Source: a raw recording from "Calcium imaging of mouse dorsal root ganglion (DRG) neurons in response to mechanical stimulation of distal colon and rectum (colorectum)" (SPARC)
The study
Mouse colorectum, spinal nerves and dorsal root ganglia (DRG, T12 to S1) are kept alive ex vivo, still connected. The authors stimulate the colorectum by distension, mucosal shear and chemicals and image whole ganglia, to characterise the chemosensitivity of colorectal afferents and locate their cell bodies.

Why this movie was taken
It is one of many recordings, not chosen for its content, and may be uneventful. It shows the T12 DRG of a male, 14.5 weeks, saline group. VGLUT2 sensory neurons express GCaMP6f (brighter when calcium rises); only a small share of them serve the colon. The stimulus, read from the file name, is probably graded distension (steps from 15 to 60 mmHg); onset times are not recorded. Top: widefield fluorescence, reduced in size. Bottom: the same field, aligned, showing each spot's rise over baseline relative to its surroundings (black none, white 4%), lightly smoothed; it hides whole-field changes, and movement, focus shifts, debris or dust can light it up. 172 frames, 0 to 39.9 s, about 0.23 s apart; one in 14 of 2400 kept, so brief events can be missed. The record's frame rate and pixel size do not fit this file; scale unknown.

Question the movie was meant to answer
Does calcium change in any cells of this ganglion during the recording, and if so where and when?

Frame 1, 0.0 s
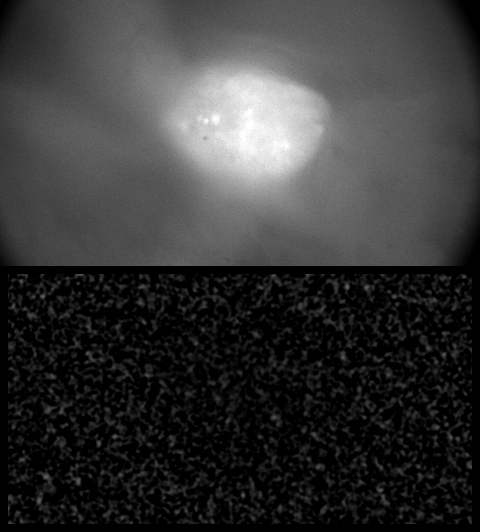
The T12 ganglion holds the cell bodies of sensory neurons whose single axon splits, one branch running to peripheral tissue and the other to the spinal cord. Only a small share of them reach the colorectum, probably through the splanchnic pathway. When the wall is stretched, mechanically gated channels in the endings should depolarise them, and spikes travel up the nerve. In other DRG work, spikes invading the soma open voltage-gated calcium channels, and GCaMP6f brightens within a fraction of a second, then fades over about a second as calcium is cleared. A train of spikes during distension would sum into a larger, longer rise, so this recording asks which somata, if any, receive such trains.

At this moment the ganglion appears quiet. It glows as a compact oval against the dim nerve and surrounding tissue, which fits resting GCaMP6f in many packed VGLUT2 neurons blurred together by widefield light, plus some autofluorescence. A few compact bright spots near one end are probably somata with high expression or raised resting calcium, perhaps stressed cells; brightness alone does not mean firing. The rise-over-baseline map shows only fine noise, inside and outside the ganglion alike, with no soma-sized rise. Whether distension has begun is unknown.

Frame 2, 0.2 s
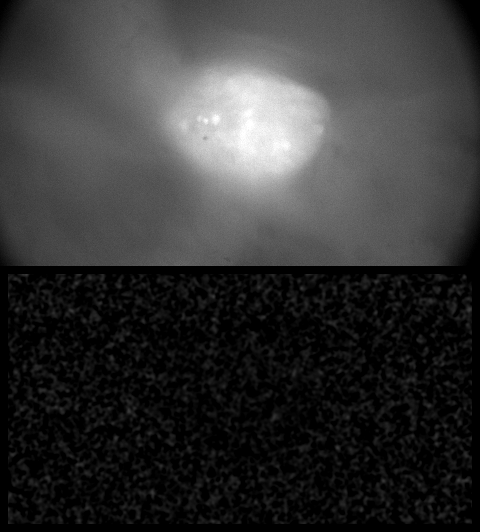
The ganglion's neurons stay at rest over this quarter second: no soma rises above baseline, and the small group of bright cells near one end holds its brightness. The faint speckle in the rise-over-baseline map weakens everywhere, outside the ganglion as much as inside, and its grains do not stay in place, so it is noise rather than calcium.

The interval is short, but it still says something. GCaMP6f usually takes longer than this to fade after a burst, so a strongly firing soma should light the same spot in both frames, and none does. Either distension has not reached the threshold of any colonic afferent here, or the few that reach T12 are silent, lie too deep, or fire too sparsely to show through the blurred glow of their neighbours. The frames cannot yet separate these.

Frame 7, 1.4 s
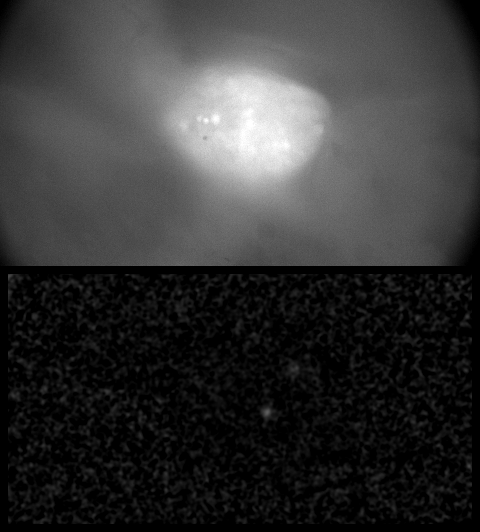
Two neurons in the half of the ganglion away from the bright cell group now seem to be taking up calcium, the first likely activity in this recording. One compact, soma-sized spot rises above the noise by about 1.2 s and is stronger at 1.4 s. A fainter, broader one appears at about the same time and holds its place, perhaps a deeper soma blurred by overlying tissue. Both lie inside the ganglion. The sharp-edged bright cells stay dark in the map and the ganglion keeps its position, so movement is an unlikely cause.

The rise is small, about 1.4% in the compact soma and under 1% in the broader one, as expected when one soma's signal is diluted by the glow of its neighbours. Building over successive frames suggests several spikes summing, though a slow indicator rise after one brief burst is possible. The near-simultaneous start hints at a shared drive, perhaps distension, but with no recorded onset, spontaneous firing or a non-colonic input remains possible.

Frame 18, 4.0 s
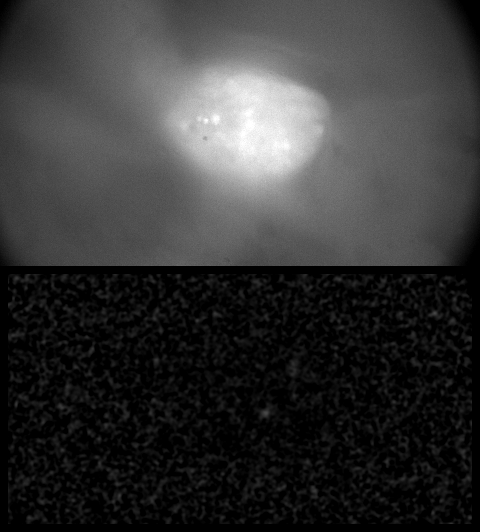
The compact neuron probably fires in separate bouts. Its calcium signal falls from about 1.4% at 1.4 s, sinks almost into the noise between 2.1 and 2.8 s, then reappears at the same place at 3.0 s and flickers around 1% up to the present, not far below its first height. A fall over about a second fits spikes stopping or thinning out while pumps and buffers clear calcium from the soma. The abrupt return suggests new spikes, and the uneven level since then suggests that they keep arriving irregularly.

The broader neuron behaves differently: its rise, still under 1%, eases only slightly and is present now, with no pause of its own. The two somata are therefore not copying one spike pattern, and a common movement would hardly dim one and spare the other. They could still be answering the same stretch with different discharge, but spontaneous or irregular firing is at least as plausible. No other soma has joined them.

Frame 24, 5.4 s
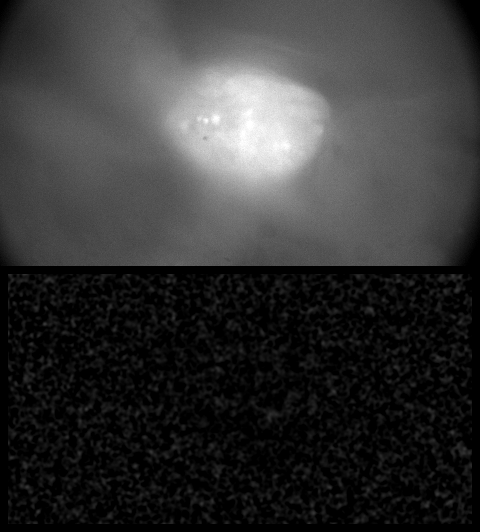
Both candidate neurons lose their calcium signal together. The compact one strengthens slightly at 4.2 s, perhaps from another spike or two, and weakens at 4.4 s; by 4.7 s both it and the broader one have sunk into the noise. Firing has probably stopped, and pumps and buffers have returned the somata to near rest. GCaMP6f can fade within a few hundred milliseconds after a small transient, so the joint fall hints at a pause in a shared input, though coincidence between two weak signals is possible.

A shift of the ganglion is a poor explanation, because its tissue pattern neither moves nor loses sharpness as the signals vanish. In a similar lumbosacral preparation each distension step lasted 5 s (PMC6513768), so the end of a step could produce such a pause, but nothing here reports the pressure. At 5.1 to 5.4 s a faint, diffuse patch appears beside the compact neuron's place, not squarely on it, too weak to call a new burst. No sustained or spreading response to distension is evident.

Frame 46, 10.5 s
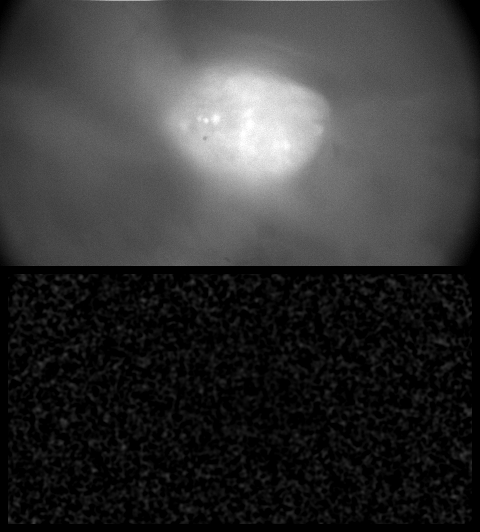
A neighbour of the compact neuron probably takes up a little calcium, and the ganglion then goes quiet. The faint patch of 5.1 to 5.4 s firms into a soma-sized spot that is strongest, at about 1%, near 6.1 s, is weak by 7.0 s and is gone by 7.7 s. A fall over about a second fits a few spikes followed by calcium clearance. The spot's centre lies about one soma's width from the compact neuron, which itself stays at rest, so this is more likely an adjacent cell than a new bout of the same one. A fainter smudge at the broader neuron's place near 6.3 s is too weak to count as firing.

From 7.9 to 10.5 s no soma rises clearly, so nothing here resembles the summed, sustained calcium expected from an afferent driven by held distension. Short, irregular signals fit sparse spontaneous firing better, although the spot is close enough to the noise that it stays provisional.

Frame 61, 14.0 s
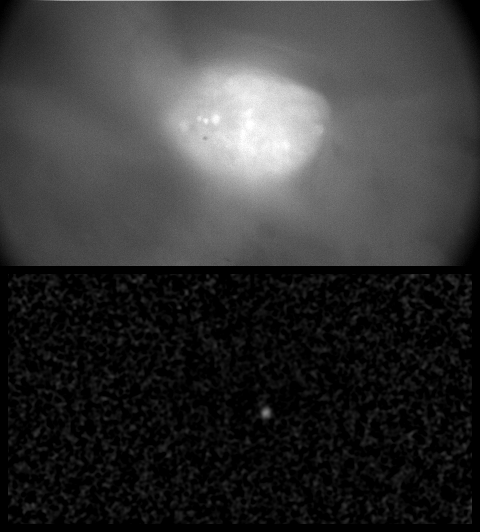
The compact neuron takes up calcium again, the clearest activity so far. Every soma is at rest through 13.1 s; the spot reappears at 13.3 s, stands out by 13.5 s, and at 14.0 s is at roughly 2% over baseline and well above the noise. Growth over half a second or more suggests that spikes keep arriving and calcium entry through voltage-gated channels outpaces clearance, because a single brief burst would probably be fading by now.

The rise is centred on the place of the bouts at 1.2 to 4.4 s, in the half of the ganglion away from the bright cell group, so this is very probably the same cell firing again, more strongly, after about nine quiet seconds. The return to one place also makes the earlier weak signal more credible as calcium. The sharp-edged bright cells and the ganglion's edge stay dark in the map, so a tissue shift is a poor explanation.

A lone responder would suit a ganglion where few somata serve the colon, and a distension step could be the drive. Without a recorded onset, spontaneous firing remains possible; whether the rise is sustained will help separate them.

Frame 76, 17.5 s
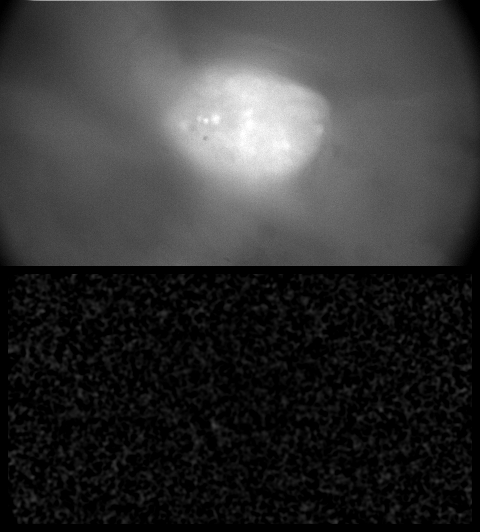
Two neurons have raised calcium together for part of this interval. The compact neuron's rise lasts about three seconds: it peaks near 14.5 s at 2 to 3%, dips by 15.2 s, recovers to almost 2% at 15.4 to 15.6 s, then falls to the noise by 16.8 to 17.5 s. The dip and recovery suggest that discharge slowed and picked up again before it stopped. This supports a spike train over a single burst. The rise was not sustained, which fits a rapidly adapting response, a short step or spontaneous bursting; splanchnic muscular afferents adapt faster than pelvic ones, and splanchnic mesenteric afferents often adapt rapidly (PMC6288476).

A second, weaker soma, nearer the bright cell group, starts at about 14.2 s while the first is still near its peak. It stays at roughly 1% until 16.3 s, dips near 16.7 s and is raised again at 17.0 to 17.5 s, always in the same place. Its fixed position over many frames, in a ganglion that does not move, makes calcium the likely cause. The two rises overlap but start about a second apart and end separately, so a shared stimulus is possible but not shown.

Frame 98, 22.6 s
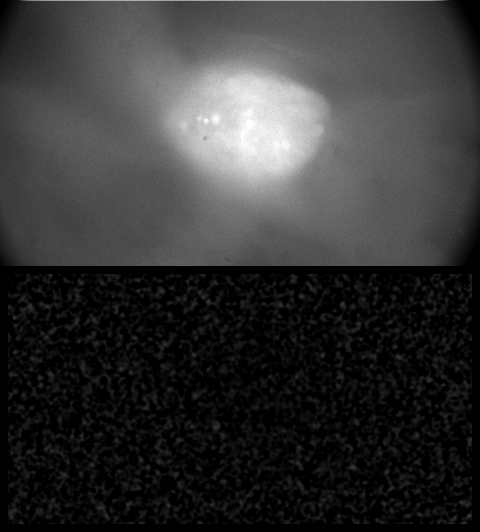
The weaker soma on the bright cell group's side is the only neuron showing calcium signals over these five seconds. Its earlier rise ends at about 18.2 s and stays in the noise through 21.2 s. It then returns at 21.7 s and holds at a little under 1% from 21.9 to 22.6 s, in the same place as at 17.5 s. A second rise lasting about a second at one fixed place, with the tissue still, is better explained by a few spikes than by noise or movement, although the signal is small.

The compact neuron that fired from about 13.3 s stays at baseline throughout, so its three-second calcium rise was not the start of sustained firing or of a rapidly repeating series of bouts. No other soma rises clearly, and the bright cell group holds its brightness.

If a distension step falls in this interval, it recruits no strongly driven afferent visible here; silent, deep or sparsely firing colonic neurons would be missed.

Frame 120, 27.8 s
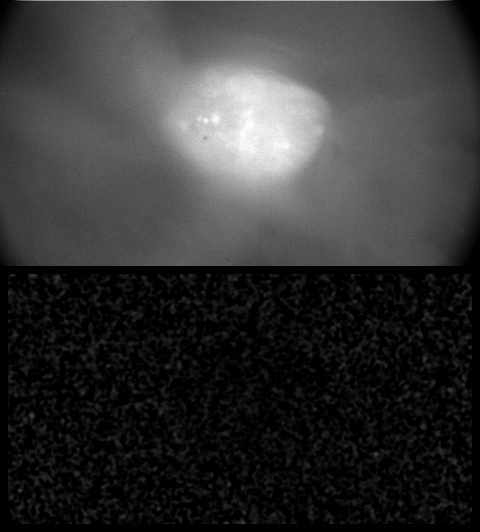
The ganglion's neurons return to rest and stay there from about 23.6 to 27.8 s. The weaker soma on the bright cell group's side fades from 22.6 s and is in the noise by 23.6 s; a flicker at its place near 24.5 s is no larger than the noise. Counting from 21.7 s, its rise lasted about a second and a half, which fits a few spikes followed by calcium clearance. The compact neuron that fired from about 13.3 s also stays at baseline, now more than ten seconds after its calcium fell.

The silence carries some weight, because the map's speckle is fainter over the bright ganglion than over the dim tissue around it, and a 2% rise like the earlier one should stand out. A train of spikes lasting seconds in a comparably visible soma is therefore unlikely here. Single spikes or deep cells could still be missed, and whether the colon is distended now remains unknown.

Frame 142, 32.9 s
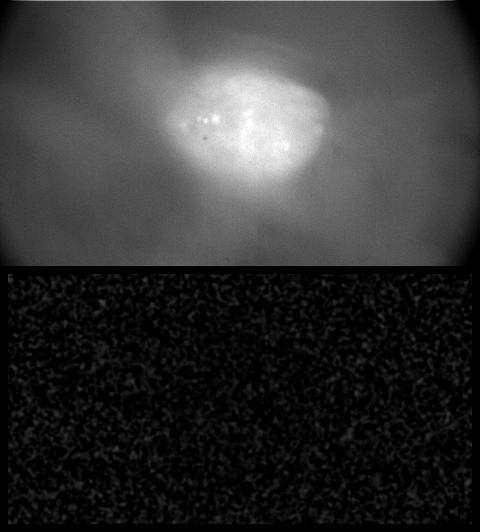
The ganglion's neurons stay at rest from 27.8 to 32.9 s. Neither the compact neuron nor the weaker soma on the bright cell group's side rises again, and the only flicker is fine noise that does not hold its place and is no stronger inside the ganglion than in the tissue around it. No visible soma has risen clearly for more than nine seconds, since the weaker soma's last signal faded.

If pressure were climbing through distension steps during this time, higher-threshold colonic afferents should join those already firing. In a similar preparation GCaMP6f separated single spikes up to about 4 Hz and stayed raised at 8 Hz (PMC6513768), so brisk firing should show as a plateau, whereas sparse spikes could fall between the sampled frames. No such recruitment appears. Perhaps the colon is not distended now, or few or no stretch-sensitive colonic neurons lie within focus in this T12 ganglion. The silence makes the earlier bouts look more like intermittent discharge than part of a graded response, but without pressure timing it cannot exclude responses to single steps.

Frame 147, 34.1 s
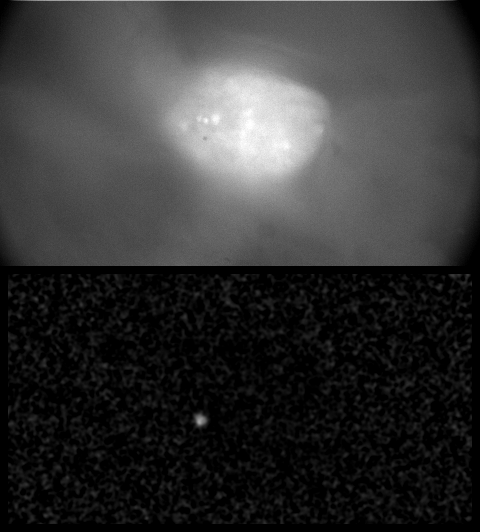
A neuron that was silent a second ago is now taking up calcium, at least as strongly as the compact neuron did. Its soma is at or barely above baseline at 33.1 s, just visible at 33.4 s, near 2.5% by 33.6 s and gains little more by 34.1 s. Most of the climb therefore happens within about a quarter of a second, which suggests a brisk burst at the start; the level since then suggests continued spikes whose calcium entry is nearly balanced by clearance.

The cell lies inside the ganglion near its margin, at the bright cell group's end. It is neither the compact neuron nor the weaker soma, which lies about two soma widths away and stays at rest. Tissue movement is unlikely, because the sharp bright cells and a nearby dark speck stay dark in the map. No other soma joins it. An abrupt, solitary start could mean that a distension step crossed this afferent's threshold, but a spontaneous burst fits equally well; its duration may help separate them.

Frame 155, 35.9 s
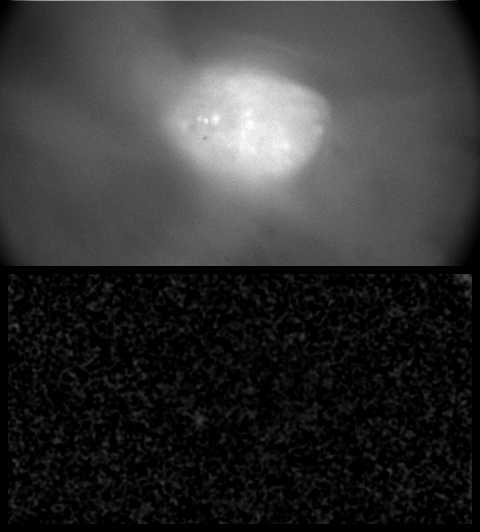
The neuron near the ganglion's margin keeps firing for about another second, then its discharge dies away. Its calcium holds near 2 to 3% from 34.1 to 35.2 s, dipping slightly at 34.3 s and recovering by 34.5 s. A plateau this long needs repeated spikes, with entry through voltage-gated channels roughly matching clearance, so it supports a train over a single burst. By 35.7 s the signal has lost more than half its height, and at 35.9 s a remnant is left. GCaMP6f can follow separate spikes up to about 4 Hz (PMC6513768), so a decline spread over most of a second could reflect slowing discharge as well as an abrupt stop followed by slow clearance in the soma.

The whole rise lasts about 2.5 s, close to the compact neuron's three, and no other soma joins it. A slowly adapting afferent would probably fire longer under a held step, but splanchnic muscular afferents adapt faster than pelvic ones and mesenteric afferents often adapt rapidly (PMC6288476). A rapidly adapting response, a brief stimulus or a spontaneous burst all fit. The ganglion does not shift as the signal fades, so movement is not the cause.

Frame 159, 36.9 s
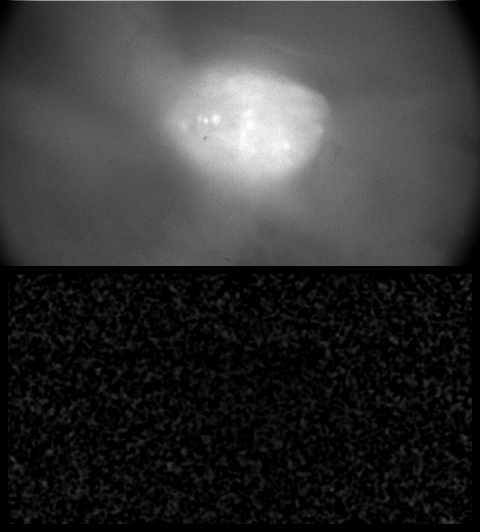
The neuron near the ganglion's margin completes its return to rest. Its trace of raised calcium persists at 36.2 s, is barely separable from noise at 36.4 s and is gone by 36.6 s, with no second bout by 36.9 s. This faint tail, lasting about half a second after the steep drop, fits pumps and buffers removing the last calcium and GCaMP6f releasing it once spikes have stopped, although an isolated late spike could have prolonged it.

No other soma rises convincingly. A weak streak over the mottled centre of the ganglion at 36.2 to 36.4 s overlaps with the fading glow at the field's edge, so slight movement is at least as likely as firing. That glow began only as the neuron's signal was falling, so it cannot explain the earlier rise. The bout therefore still looks like a short, solitary discharge, with neither sustained firing nor recruitment to point to held distension.

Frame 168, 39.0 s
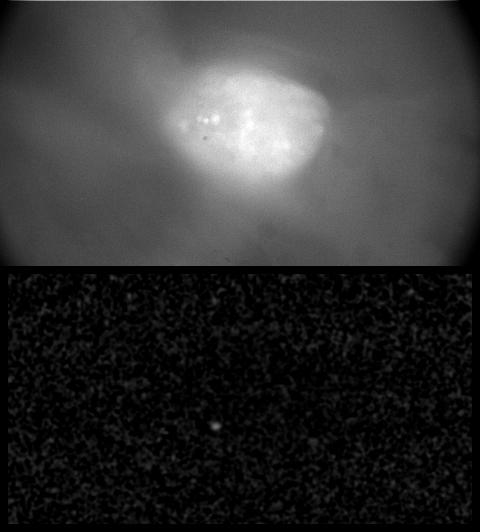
The weaker soma on the bright cell group's side is taking up calcium again, more strongly than before. It is at baseline through 37.6 s, begins to show at 37.8 to 38.0 s, reaches about 1.3% by 38.3 s and about 2% at 39.0 s. This climb is slower than the margin neuron's, which suggests spikes arriving at a more modest rate, each adding calcium before the last is cleared.

The spot is centred where this soma rose at 14.2 to 18.2 s and 21.7 to 23.1 s, about two soma widths from the margin neuron, which stays at rest. Two neighbouring cells have therefore risen in turn, their starts about four and a half seconds apart. Because the weaker soma was active twice before without the margin neuron, it does not need that neighbour to fire. Recurrent bursting could come from spontaneous activity, or perhaps from rhythmic contractions of the colon pulling on its endings, which this movie cannot show. No other soma joins, and the bright cells and speck stay dark in the map, which argues against movement.

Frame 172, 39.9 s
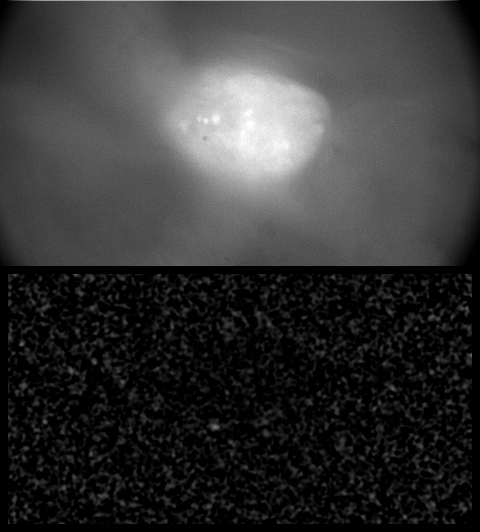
The weaker soma keeps its calcium raised until the recording ends. It holds between about 1 and 2% from 39.0 to 39.9 s, so repeated spikes are probably still bringing in calcium about as fast as pumps remove it. Noise rises across the whole map in the last frame, and there is no sign that firing is slowing. This bout, its strongest, has lasted at least 1.9 s, and its end is not recorded. The margin neuron stays at rest beside it. A faint patch over the mottled centre at 39.7 s is too weak and brief to count as another cell.

Calcium therefore does change in this ganglion, most clearly in three somata: the compact neuron at about 1 to 4.5 s and 13.3 to 16.6 s, the margin neuron from about 33.4 to 36 s, and the weaker soma at 14.2 to 18.2 s, 21.7 to 23.1 s and from 38.0 s onward. A few cells firing in short, separate bouts could be sparse colonic afferents or spontaneous discharge; without pressure timing, the movie cannot decide.

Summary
The T12 ganglion packs together the somata of sensory neurons, a few of which probably serve the colorectum. Spikes reaching a soma should open calcium channels and brighten GCaMP6f; pumps and buffers then restore rest. Most visible neurons showed no change. Three rose in short, separate bouts. A compact neuron in the half away from the bright cell group was active at about 1 to 4.5 s (near 1%, with a dip) and more strongly from 13.3 to 16.6 s. A weaker soma on the other side rose at 14.2 to 18.2 s, 21.7 to 23.1 s, and from 38.0 s to the end. A neuron nearer the margin, about two soma widths from it, was active once, from 33.4 to about 36 s. Two fainter signals, a broad one until about 4.5 s and one beside the compact neuron near 5 to 7 s, remain uncertain.

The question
Partly answered. Calcium very probably changes in three somata, at the places and times above, peaking at about 2 to 3% over baseline. Each returned to one fixed place or held it over many frames, while the ganglion neither shifted nor lost focus, so movement is an unlikely cause. No progressive recruitment or sustained response appears. The cause is not answered: pressure timing is missing, colonic identity is unknown, and brief, deep or whole-ganglion changes could be missed.

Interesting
1. The weaker soma fired repeatedly, and it also rose twice (about 14 to 17.5 s and 31 to 38 s) in a mucosal-shear recording of the same ganglion, where the compact and margin neurons stayed silent. This could mean spontaneous bursting, or a colonic afferent that responds to both stimuli; splanchnic muscular-mucosal afferents have not been found in mouse (PMC6288476), which favours the first slightly. Confidence: high for recurrence, low for cause. Test: recordings without stimulus, synchronised pressure and flow, and retrograde tracing from the colon.

2. The margin neuron and the weaker soma were active in turn, starting about four and a half seconds apart. Cross-excitation through satellite glia is possible, but the weaker soma also fired without its neighbour, and in young adult mice no injected neuron was dye-coupled to the glia of neighbouring neurons (PMC9916822), so chance or a shared input is likelier. Confidence: high for two cells, low for coupling. Test: repeated recordings with gap-junction blockers.

3. The two strongest bouts lasted about 2.5 to 3 s. This could mean rapidly adapting afferents, which are common in the splanchnic pathway (PMC6288476), brief stimuli or spontaneous bursting. Confidence: moderate for duration, low for cause. Test: analyse all 2400 frames with pressure, then block conduction in the nerve.

4. The brightest cells showed no visible calcium change. They could be silent, damaged with high resting calcium, or autofluorescent; the very brightest reach the ceiling of the displayed range, which could hide a rise in the fluorescence view. Confidence: moderate for steadiness, low for cause. Test: potassium depolarisation, a viability dye and GCaMP-negative controls.

